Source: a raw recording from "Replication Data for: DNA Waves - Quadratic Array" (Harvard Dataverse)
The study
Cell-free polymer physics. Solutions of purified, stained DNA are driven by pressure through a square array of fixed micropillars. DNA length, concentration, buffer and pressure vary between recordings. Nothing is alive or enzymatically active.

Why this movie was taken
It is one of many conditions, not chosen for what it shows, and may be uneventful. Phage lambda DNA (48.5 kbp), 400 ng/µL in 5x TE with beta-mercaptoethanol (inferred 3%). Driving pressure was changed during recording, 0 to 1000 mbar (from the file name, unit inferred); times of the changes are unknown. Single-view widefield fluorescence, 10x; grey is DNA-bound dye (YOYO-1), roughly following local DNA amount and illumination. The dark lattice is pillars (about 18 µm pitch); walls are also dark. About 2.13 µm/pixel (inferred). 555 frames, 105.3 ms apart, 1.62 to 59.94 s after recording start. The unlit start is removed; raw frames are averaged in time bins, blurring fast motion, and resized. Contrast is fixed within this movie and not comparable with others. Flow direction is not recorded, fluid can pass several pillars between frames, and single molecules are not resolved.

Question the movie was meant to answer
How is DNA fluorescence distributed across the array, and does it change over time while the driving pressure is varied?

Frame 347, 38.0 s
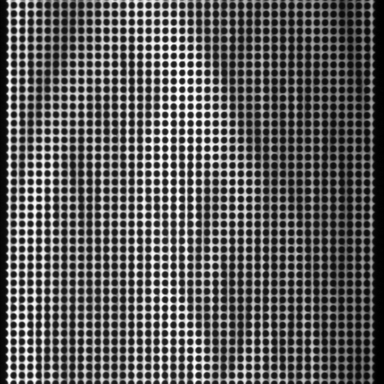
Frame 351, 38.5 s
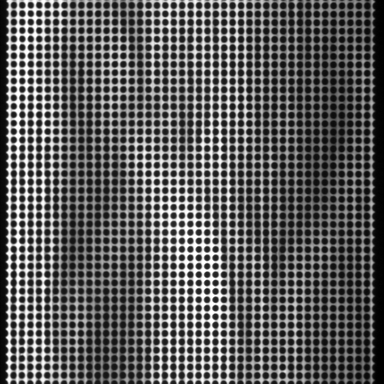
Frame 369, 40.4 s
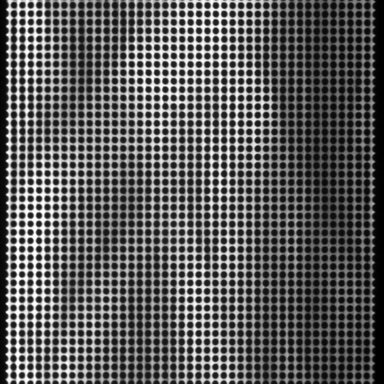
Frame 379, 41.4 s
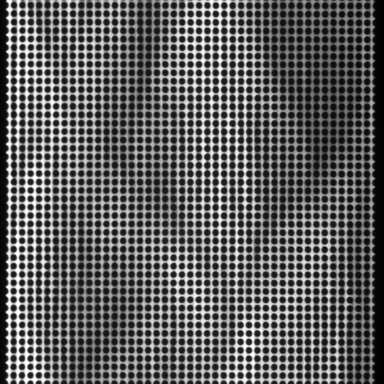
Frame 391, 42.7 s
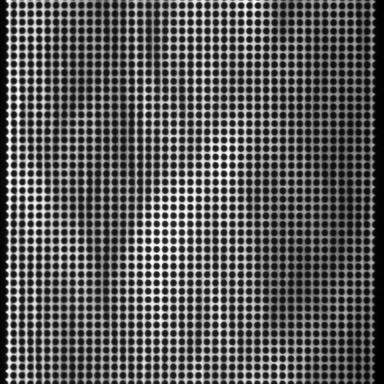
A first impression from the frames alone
Along-flow patches arise from resident solution that was nearly uniform along the flow, too soon to have been carried in. Frames: at 36.6 s the resting DNA forms a smooth band nearly parallel to the walls, with little variation along the flow. Motion starts near 37.3 s. By 38.0 s a slanting DNA-rich patch sits in the downstream part of the field, displaced toward the far wall from the resting band, with poor zones on both sides. The field is about 45 pitches (about 0.8 mm) long. In 0.7 s, the measured 0.5 to 0.7 mm/s carries solution at most about 0.35 to 0.5 mm, so the furthest-downstream part of this patch probably did not come from outside the field. Knowledge: unequal but steady lane speeds cannot create along-flow variation from a profile that is uniform along the flow. Inference: at least the first patches are made inside the array by cross-lane or out-of-plane DNA transport, or by local filling of pillar dead zones. The notes left local generation and upstream supply unresolved; this onset favours local generation for the earliest patches.

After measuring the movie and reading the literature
First DNA-rich stripe forms inside the viewed area
Each time pressure restarts the flow, the pockets between pillars lose about a third of their DNA signal within about half a second and then refill unevenly along slanted lines, and in one of three restarts the first DNA-rich stripe can be shown to form from DNA already in view.

The strongest tests, tracer beads and unbinned raw frames, cannot be run here, so true fluid speed is untested. Within that limit the observation holds: at rest before the third onset DNA varies along the flow by a few per cent, motion starts at 37.31 s, and within 0.4-0.7 s a slanted DNA-rich stripe stands in the downstream half. Weak oblique edges do exist at rest.

The original speed argument needs repair. The 0.5-0.7 mm/s is pattern speed; resting texture reaches about 1.0 mm/s at this onset and 1.3-1.4 mm/s at the others. Using tracked displacement, contrast in rows still holding resident fluid exceeds anything in the rest field at 3 of 3 onsets. It survives a 1.5-fold speed error clearly at 1 of 3, the third; onsets 1 and 2 become marginal, and at two-fold little can be tested. At frame 344 itself there is no excess yet. I therefore claim local generation for onset 3 only. The first lines at onsets 1 and 2 lie in rows that upstream fluid may have reached, and some patches do enter from upstream.

At pillar scale, the pockets between successive pillars dim relative to side gaps at 3 of 3 onsets, to 0.55-0.56, then recover to a plateau of 0.75; the plateau never falls below 0.719. The trough survives changes in smoothing, removal of gamma correction and three-frame averaging (0.58-0.59). A slanted line of pockets brightens first at 3 of 3. My earlier wording was too strong: these pockets also dip, then refill, and the line moves more slowly than the fluid only at first. Pocket/lane ratio does not correlate with patch brightness until frame 345, so dead zones as the cause are inferred.

Width-summed brightness varies only 1-3% along the flow, consistent with lateral exchange, but total brightness drops 6-8% at each onset, so DNA conservation is not shown. Time binning blurs motion and blends frames; it would weaken stripes and the trough and is unlikely to create them. Depth projection could hide out-of-plane movement or faster fluid, and focus or pillar bending could add to the brightness dip. A fixed seed site is hinted at in one matched stage but not established.

The nearest paper opened, PMC10603618, reports depleted dead zones, then vortices, then waves as velocity rises; PMC10893274 reports that waves need about 50 rows to form. Local generation is thus expected. The source paper could not be opened. What remains possibly new is the order in time at start-up.

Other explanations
1. Carried in from upstream. About 0.12 for the first onset-3 stripe, about 0.35 for onsets 1 and 2; likely for the patch entering at bottom right at frames 344-345. Against at onset 3: the line spans about 200 rows within one to two frames while texture moves 33-42 px/frame. For: texture is a depth average and mid-depth fluid may be faster; at 2 times the speed few resident rows remain.
2. Hidden resting variation merely advected. About 0.08 as sole cause. For: oblique edges exist at rest and correlation with the advected rest field is still 0.81 at 343 and 0.40 at 344; they may bias where the line forms. Against: -0.05 at 345, and amplitude grows from 0.022 to 0.073.
3. Fixed device feature as seed. About 0.3 as a contributor. For: dead-zone maps at one matched stage correlate in 3 of 3 onset pairs (r 0.23-0.34, shift-null 95% 0.12-0.14), sharing sites near x 155-172, y 80-120. Against: over the six stages only 10 of 18 comparisons exceed the null; main lines at onsets 1 and 2 lie elsewhere; no damaged pillar seen. A static sampling bias remains possible.
4. Averaging, projection or display artefact. Under 0.05 for the patches: no duplicates, at most 1% near saturation. For dead zones: trough persists without smoothing, with more smoothing, without gamma correction. Depth projection, focus or pillar bending could contribute to the brightness dip.

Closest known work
Nearest: PMC10603618 (opened, passages). Same: 400 ug/ml lambda DNA; as velocity rises, DNA-depleted dead zones form first, then vortices, then waves; waves go with accumulation and washing of DNA at pillars; wave angle attributed to axial flow against lateral build-up. Differs: triangular pillars, ordered by velocity and not by time after switching on.
PMC10893274 (opened, passages). Same: near-identical quadratic array and solution; stagnation zones precede all other effects; waves need about 50 rows to form, so they arise inside the array; disordered-array patterns recur after pressure is cycled. Differs: no start-up sequence in passages read.
PMC9611613 (opened, passages): concentration instabilities in a displacement array; no dead-zone start-up in passages read.
PMC6473764 (abstract only): two-fluid stress-driven migration; different geometry, a lead for mechanism.
Left as new: the time-resolved start-up, with dead-zone depletion undershooting its steady level before slanted lines refill.

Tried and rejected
'Pockets on the line stay filled': rejected, they dip at 3 of 3 onsets and refill.
'Line drifts several times more slowly than fluid': withdrawn. Refitted at fixed slope, onset 3 moves 6, 10, 10, 14 px sideways per frame (equivalent to 15, 25, 25, 35 px along flow), slower than texture only at first; onset 1 moves 4, 18, 10 px, near pattern speed; onset 2 moves 2, 4, 8 px, slow then faster. Drift of a line is also ambiguous along its own length.
0.5-0.7 mm/s as fluid speed: rejected.
Advection of the rest profile as sole cause: rejected at onset 3 from frame 345.
First line fit returned NaN and was discarded, redone in a check.
Visible damaged pillar: none; brighter cores at (181, 224-240) lie elsewhere.
Steady map as cause of shared sites: not supported for onset 1; onset-3 values 0.36-0.69 share a denominator and are no evidence.

